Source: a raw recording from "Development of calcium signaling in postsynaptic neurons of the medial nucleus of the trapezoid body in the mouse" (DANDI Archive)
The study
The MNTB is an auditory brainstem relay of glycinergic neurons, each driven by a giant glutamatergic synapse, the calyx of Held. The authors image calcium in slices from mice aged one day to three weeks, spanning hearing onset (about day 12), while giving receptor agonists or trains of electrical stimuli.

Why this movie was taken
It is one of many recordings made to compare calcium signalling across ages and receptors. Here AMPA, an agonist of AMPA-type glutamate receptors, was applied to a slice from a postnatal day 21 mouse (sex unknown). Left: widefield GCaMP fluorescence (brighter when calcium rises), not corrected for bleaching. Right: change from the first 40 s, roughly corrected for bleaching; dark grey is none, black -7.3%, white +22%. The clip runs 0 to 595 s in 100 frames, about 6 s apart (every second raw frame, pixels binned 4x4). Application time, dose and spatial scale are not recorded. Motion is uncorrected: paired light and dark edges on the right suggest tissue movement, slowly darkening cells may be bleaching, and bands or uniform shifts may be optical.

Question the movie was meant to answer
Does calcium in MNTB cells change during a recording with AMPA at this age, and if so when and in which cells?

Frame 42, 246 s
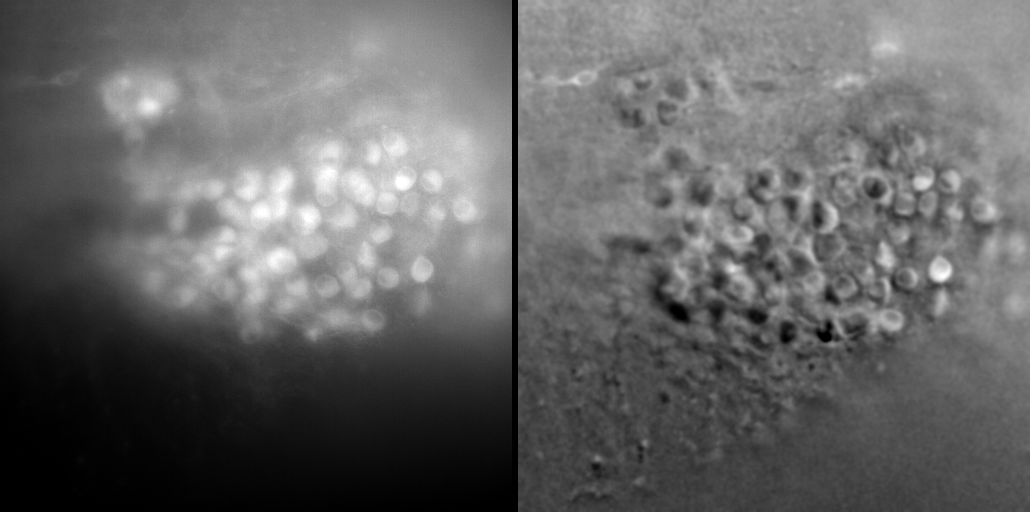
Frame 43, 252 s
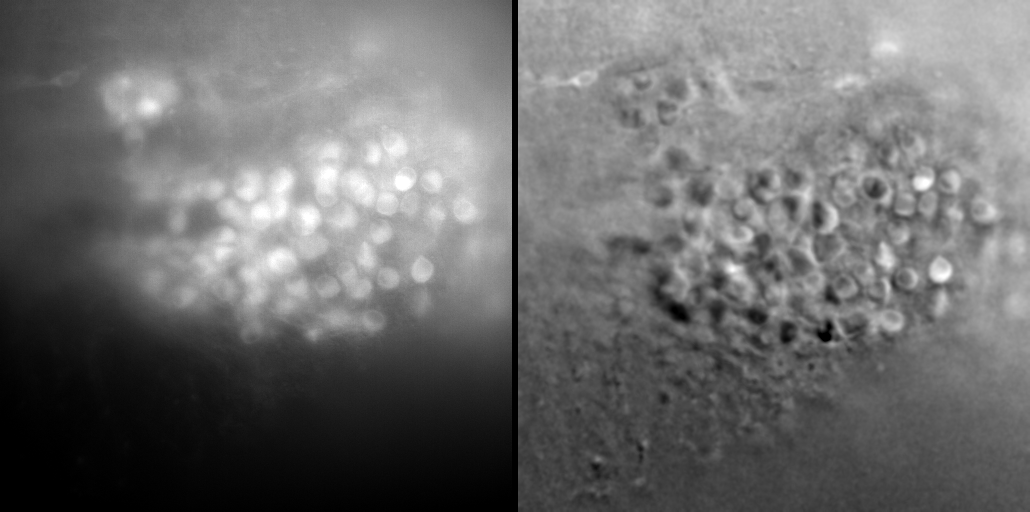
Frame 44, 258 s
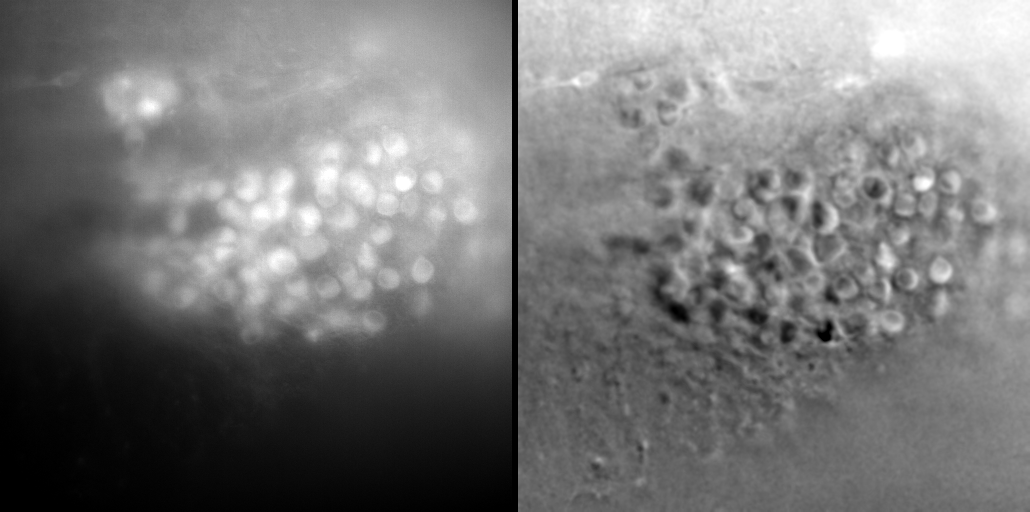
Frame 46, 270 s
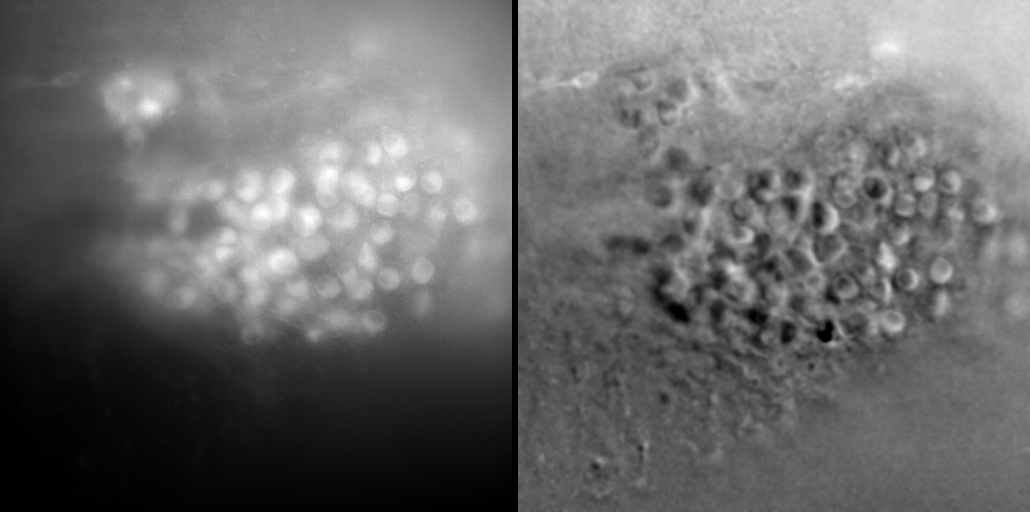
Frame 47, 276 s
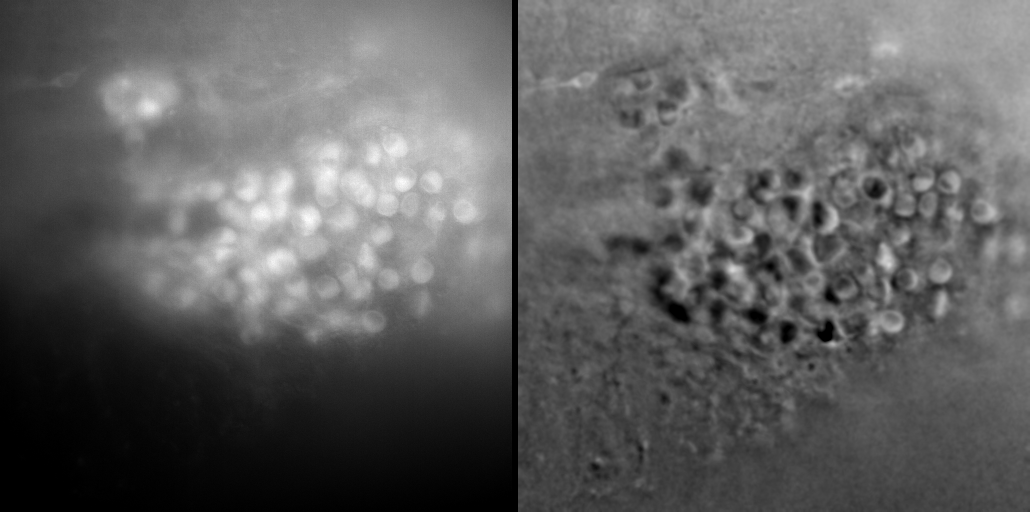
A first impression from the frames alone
The first calcium episode is mainly outside the MNTB somata. Frames: from 240 to 258 s the largest fractional rise is in cell-poor tissue above the nucleus and beyond its far end. Two small ring-like or process-bearing structures outside the nucleus light up, most MNTB somata rise only with the background, and the small cluster barely joins in. The signal then decays over several frames. Knowledge: bath AMPA acts on any cell with AMPA receptors, and glia can also respond to transmitter or potassium released by neurons. Inference: glia, vessel-associated cells, or axons and dendrites may be the main responders at P21 while principal somata stay restrained. A dim baseline exaggerates fractional change, but uniform added light should then have been strongest in the very dim tissue below the nucleus, which gains little. Part of the step at 258 s is optical flicker.

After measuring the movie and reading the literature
AMPA's first calcium rise mostly bypasses MNTB cell bodies
In one brainstem slice from a three-week-old mouse recorded with AMPA, the first brightening, probably calcium, came mainly from tissue and thin processes beside an auditory relay nucleus, while 50 of its 53 measured cell bodies did not clearly brighten beyond the haze around them.

Three tests that would settle the cause cannot be run on this file: whether AMPA triggered the event, which cells responded, and at what depth. The clear pattern was also not repeated in any of five other movies. What follows is one slice.

The observation itself holds. Flicker adds up to about 5% at the top of the image, so I compared frames in similar flicker states. From frame 41 to 43 the top right gained 127 units (8.3%), the nucleus 53 (2.9%) and the dark bottom 7 (1.2%). Charging all remaining flicker difference to the top right leaves about twice the nucleus's gain. The excess is at the top and right; in absolute units top left only equals the nucleus.

Of 53 nucleus somata, 50 showed no clear rise beyond their surroundings (3 exceeded by more than 30 units; none in quiet windows), whichever surround size was used. An artificial rise of 3% added to all somata was flagged in 53 of 53, 2% in 36 and 1% in 9, so small responses may be missed. The three exceptions include the strongest compact change measured, so 'mainly outside' is right and 'only' would be wrong. A test without hand-picked cells agrees: from frame 40 to 42 local structure in the top strip strengthened by 16%, and in the nucleus without the exceptions by under 1%. This step precedes the soma blur and tissue shift from frame 44. Against that, outside structures had been sharpening slowly for minutes and stayed bright after the haze fell, so focus may contribute.

What responded is inferred. GCaMP6f is driven by GlyT2-Cre, in glycinergic cells, with labelled terminals in neighbouring nuclei. That favours glycinergic processes or out-of-plane neurons over the first reader's glia or vessels, but does not exclude either those or MNTB dendrites.

Comparison movies are mixed. One of two P21 AMPA movies is weakly similar and one is not. DHPG in the same animal shows no comparable episode. In two P14 AMPA movies 4 of 12 and 10 of 37 somata stand out, yet even there the surround carries most of the rise. An age effect is not shown.

The passages read from the source paper measure in-focus cells normalised to starting brightness, with no surround subtraction mentioned. The nearest work opened is on striatal cholinergic neuropil, which leads and differs from somata. The remaining novelty is this instance in the MNTB. Its practical inference is that a 3% rise in a P21 soma ROI can be mostly scattered light; DNQX, a counterstain and optical sectioning would test it.

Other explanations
1) Focus, swelling-related scattering or illumination accounts for much of the brightening outside: about 15%. For: slow earlier sharpening, about 1 px movement and soma blur from frame 44, top-strip sharpness rising again at frames 46-50. Against: abrupt step at frames 41-42 while soma sharpness is flat and shift is <=0.3 px; brief transients in two somata at the same time; similar-state pairs.
2) MNTB principal cells respond in dendrites, axons or below focus while imaged somata do not: about 15%. For: same labelled cells, no identity test. Against: peak lies at top right, away from the densest labelled somata.
3) Glia or vessel-associated cells (first reader's idea): about 10%. For: thin process with a swelling and sustained signal; the authors call Cre activity in the line unknown. Against: reporter driven by GlyT2-Cre; no glial expression mentioned in the passages read.
4) Damaged or calcium-loaded somata could not respond: about 5% as main cause. For: somata are bright at baseline. Against: 7 of 53 exceed surround by >30 units at 409-439 s versus 1 of 53 in a late quiet window, though movement is larger by then.

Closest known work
Nearest: PMC6338468 (opened, passages): GCaMP6s in striatal cholinergic interneurons; a diffuse cell-type neuropil signal distinct from, and about 2 s ahead of, somata, also seen widefield in slices. Same: neuropil-led, cell-type-restricted signal. Different: region, cell type, spontaneous rather than drug application. Left as new: only that one P21 MNTB slice in an AMPA recording shows this around the nucleus.
PMC13679670 (opened): source paper, same preparation; somatic ROIs only.
PMC7647397 (opened, passages): axons and distal dendrites often have larger fractional changes than somata; cortical widefield model.
PMC4162373 (opened, passages): GlyT2 innervation reaches adult levels in SPN by P7 and LSO by P12; anatomy.
PMC9304775 (opened, passages): MNTB single-cell transcriptomes with neuron and astrocyte clusters; it did not answer which glia respond.
PMC5823956 (abstract only): neuropil contamination of soma ROIs.
PMC11232372 (abstract only): GCaMP-filled injured neurons in slices.

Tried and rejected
Flicker as the whole cause: rejected even if the residual state difference is all flicker. The fitted coefficient is pulled up by the event, so corrected top values are probably low. Dim-baseline exaggeration: rejected by absolute units for the top and far right, not for top left or left. Hand-picked structures: replaced by the unselected pattern-gain test. Annulus size: no effect.

Could processing produce it? 4x4 binning and 1.5 px smoothing cannot create a region-wide gradient. Keeping every second frame can hide brief somatic transients and limits timing to about 6 s. Contrast clipping affects 0.7% of nucleus pixels at frame 43; 4 of 53 somata have >10% clipped pixels (one exception, x402,y181, is 92% clipped, so its raw rise is a lower limit), but the dF/F panel, which is unaffected by that clip, agrees. The right panel's bleaching correction was not used for regional sizes.

Withdrawn: a left-to-right delay (half-rise frame 41.0 to 41.9) is less than one frame interval and rests on interpolation. It runs the other way in rec_16244243. It is not used as evidence.

